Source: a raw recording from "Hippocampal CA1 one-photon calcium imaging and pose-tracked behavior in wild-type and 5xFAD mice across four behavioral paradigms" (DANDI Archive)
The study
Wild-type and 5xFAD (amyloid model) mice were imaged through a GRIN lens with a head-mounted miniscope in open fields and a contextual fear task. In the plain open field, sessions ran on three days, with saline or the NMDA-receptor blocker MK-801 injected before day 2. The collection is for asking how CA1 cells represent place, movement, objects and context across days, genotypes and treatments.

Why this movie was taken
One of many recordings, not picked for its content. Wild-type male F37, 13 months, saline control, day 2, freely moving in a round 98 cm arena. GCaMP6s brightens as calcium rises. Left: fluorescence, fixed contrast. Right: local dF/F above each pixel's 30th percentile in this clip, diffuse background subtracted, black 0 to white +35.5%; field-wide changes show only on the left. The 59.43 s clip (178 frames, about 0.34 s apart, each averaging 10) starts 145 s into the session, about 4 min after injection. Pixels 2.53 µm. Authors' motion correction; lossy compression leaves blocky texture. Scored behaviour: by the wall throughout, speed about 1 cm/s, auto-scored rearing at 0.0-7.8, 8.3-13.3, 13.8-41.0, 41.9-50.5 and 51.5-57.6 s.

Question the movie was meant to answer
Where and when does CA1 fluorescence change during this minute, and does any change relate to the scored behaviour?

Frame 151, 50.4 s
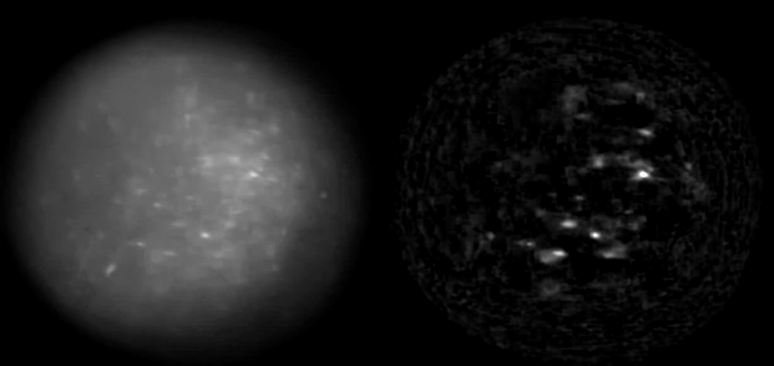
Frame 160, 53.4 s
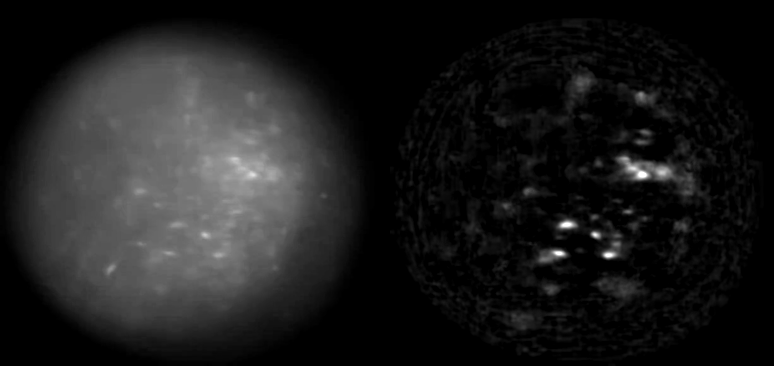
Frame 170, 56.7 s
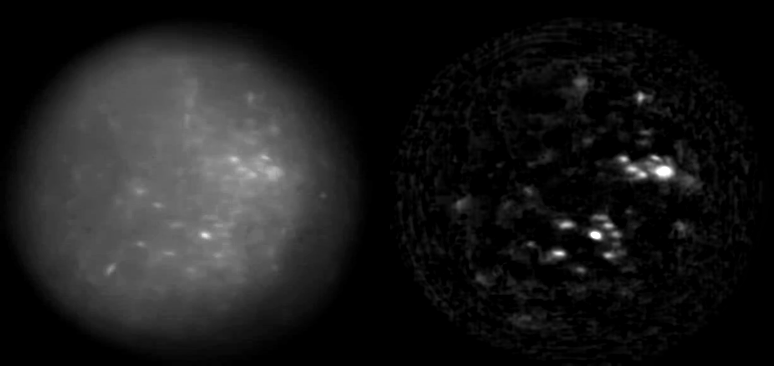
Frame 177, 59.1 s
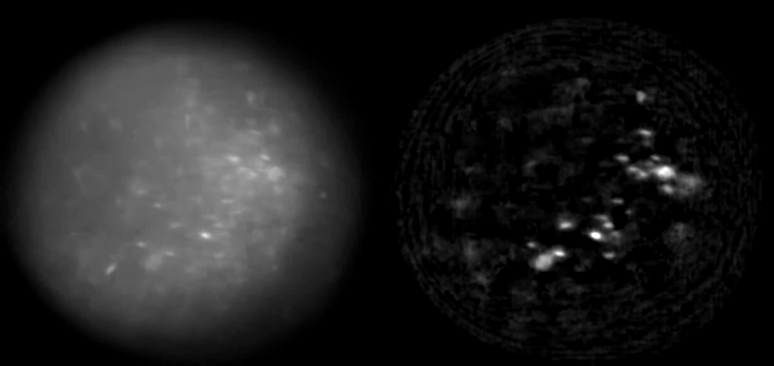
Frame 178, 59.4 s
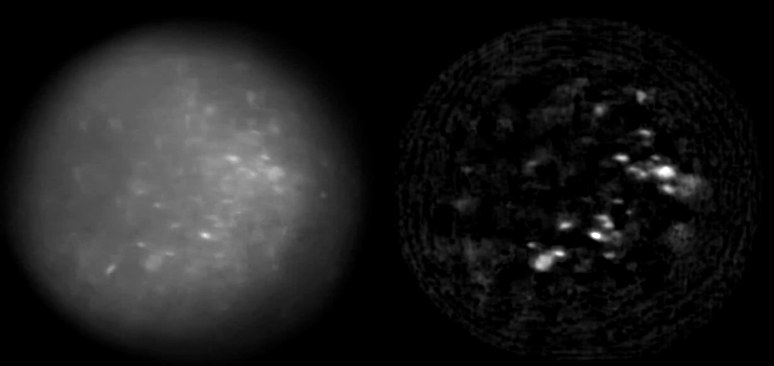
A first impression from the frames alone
Late field-wide brightening may go with displacement of the tissue relative to the lens. In the frames from 50.4 s on, the dF/F aperture appears slightly displaced and its rim carries more concentric streaks than in most earlier frames; a weaker similar look appears near 8.4 s and 42-44 s. These are the times of the broad raw rises. Inference: after motion correction pins the tissue, the aperture moves instead, so the rises may partly reflect brain shift, focus or posture rather than calcium. A link to posture would then be mechanical, not neural. The displacement is judged by eye and needs measuring.

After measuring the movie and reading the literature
Rim streaks follow brightness more than displacement
In six of six one-minute recordings from the mouse hippocampus, streaks at the rim of the processed picture rise and fall with overall brightness more closely than with measured movement of the lens edge, and in the recording in question the average late edge movement (about 1.6 micrometres) looks too small to cause the glow, whose true source remains untested.

A moving mouse can shift its brain under the lens, changing collected light without any change in neural activity. The first reader suspected this after 50 s, when the field brightened and the rim of the dF/F panel looked displaced and streaky.

What cannot be settled comes first. There is no calcium-independent channel, no uncompressed video and no shift record, and each frame averages ten after the authors' motion correction, so fast shake is invisible and the source of the light is inferred.

The brightening is real: +8.5% at 51.5-55 s and +9.8% at 58.5-59.4 s against 14-40 s. The streaks are real but strongest in the first three seconds. In 6 of 6 movies streak energy follows brightness (r 0.67-0.93) more than rim displacement. Brightening one still frame in a remade panel reproduced them; shifting its aperture did not. Display processing and compression could therefore produce this look.

Displacement is small but not nil. The calibrated fit averages 0.62 px (1.6 um) at 51.5-55 s and slightly reverses at 57-58 s while the field is still bright. A fixed aperture with extrapolated uneven light explains only part of it, leaving about 0.5-0.7 px and similar radial growth. Shift magnitude also correlates with brightness here (r 0.57) and in 4 of 6 movies. On the measured rim slope this amounts to at most about 1.5 grey levels, against 4-6 gained in the outer field and 9-10 inside. Sideways shift is thus an unlikely cause of the glow.

Focus is harder to exclude. The 2 steadiest spots keep contrast while surrounding light rises 11-14%, suggesting added diffuse light. Against this, other spots are less stable, one steady spot changes shape at the end, finest texture weakens about 10%, and the proportional rise is largest at the rim. In the 5 other movies fine texture does scale with brightness, so the added-light reading is limited to this one. Out-of-focus activity is the usual account (CNMF-E); haemodynamics and deep axial effects remain open.

One trap emerged. Texture seems to expand with the rate of brightening in 6 of 6 movies, sometimes near rearing transitions (2 of 4 testable). Re-encoding a static version of this movie reproduced the relation in 4 of 6 predictive-codec settings, not with intra-only MJPEG, at about half the real size. Codec dragging is plausible, not proven.

Verdict: brightening and streaks confirmed; displacement small and inconsistent; displacement as the cause not supported.

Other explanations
1. Lateral tissue-lens displacement causes the rises (reader). For: 0.6 px at 51.5-55 s, only partly mimicked by fixed-aperture nulls; brightness-magnitude r 0.57. Against: slightly reversed at 57-58 s while still bright, small step at onset, too few grey levels. 0.05.
2. Axial or focus change. For: radial rim growth, larger proportional rise at the rim, weaker finest texture. Against: 2 steadiest spots keep contrast and width; apparent tissue scale follows the rate of brightening (r 0.70), not its level (0.16). A change acting only on deep out-of-focus light is not excluded. 0.17.
3. Light-source or gain change. Against: landmark elasticity about 0 in this movie; patchy rise. 0.03.
4. Haemodynamic change. Not testable in one colour. 0.15.
5. On the separate tissue-expansion signal: real posture mechanics. For: scale is higher near auto-scored rearing transitions in 2 of 4 testable movies (main p<0.01, F40 p 0.006). Against: absent in 2 of 4 (F29 p 0.12, F38 p 0.68); codec dragging reproduces the relation. 0.2.

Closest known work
Nearest: PMC5871355 (CNMF-E, opened) describes large blurry one-photon background fluctuations from out-of-focus fluorescence or neuropil, haemodynamics, bleaching and z drift. Same: field-wide light. Different: in the passages read, no rim or compression test.
PMC9205633 (Minian, opened): vignetting, and sparse activity misleading registration; no aperture measurement in the passages read.
PMC9265215 (RTMC, opened): background fluctuations affect registration scores; no rim or codec effect in the passages read.
PMC7318612 (opened): axial shifts of several microns change two-photon synaptic intensity; bears on rival 2.
PMC11663848 (opened): dual-channel miniscope with a static reference, the control missing here.
What is left as possibly new: texture flow tied to rate of brightening in compressed video; only one search was made for codec effects.

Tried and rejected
Edge fit alone: under-reads shifts, so the calibrated gradient fit was added.
Reading the F48, F40 and F37 day 1 rim fits as proven shifts: estimators disagree, and day 1 has a large local glow; real shifts there are not excluded.
Static-aperture codec test of rim shift: circular, because its brightness input already contains real rim changes; replaced by interior extrapolation, where linear fields predict almost no shift or growth and quadratic ones part of it.
Tissue 'zoom' as rearing mechanics: 2 of 4 movies only.
Not possible here: full-rate shift vectors, within-frame jitter (each frame averages 10), uncompressed frames, a reference channel.

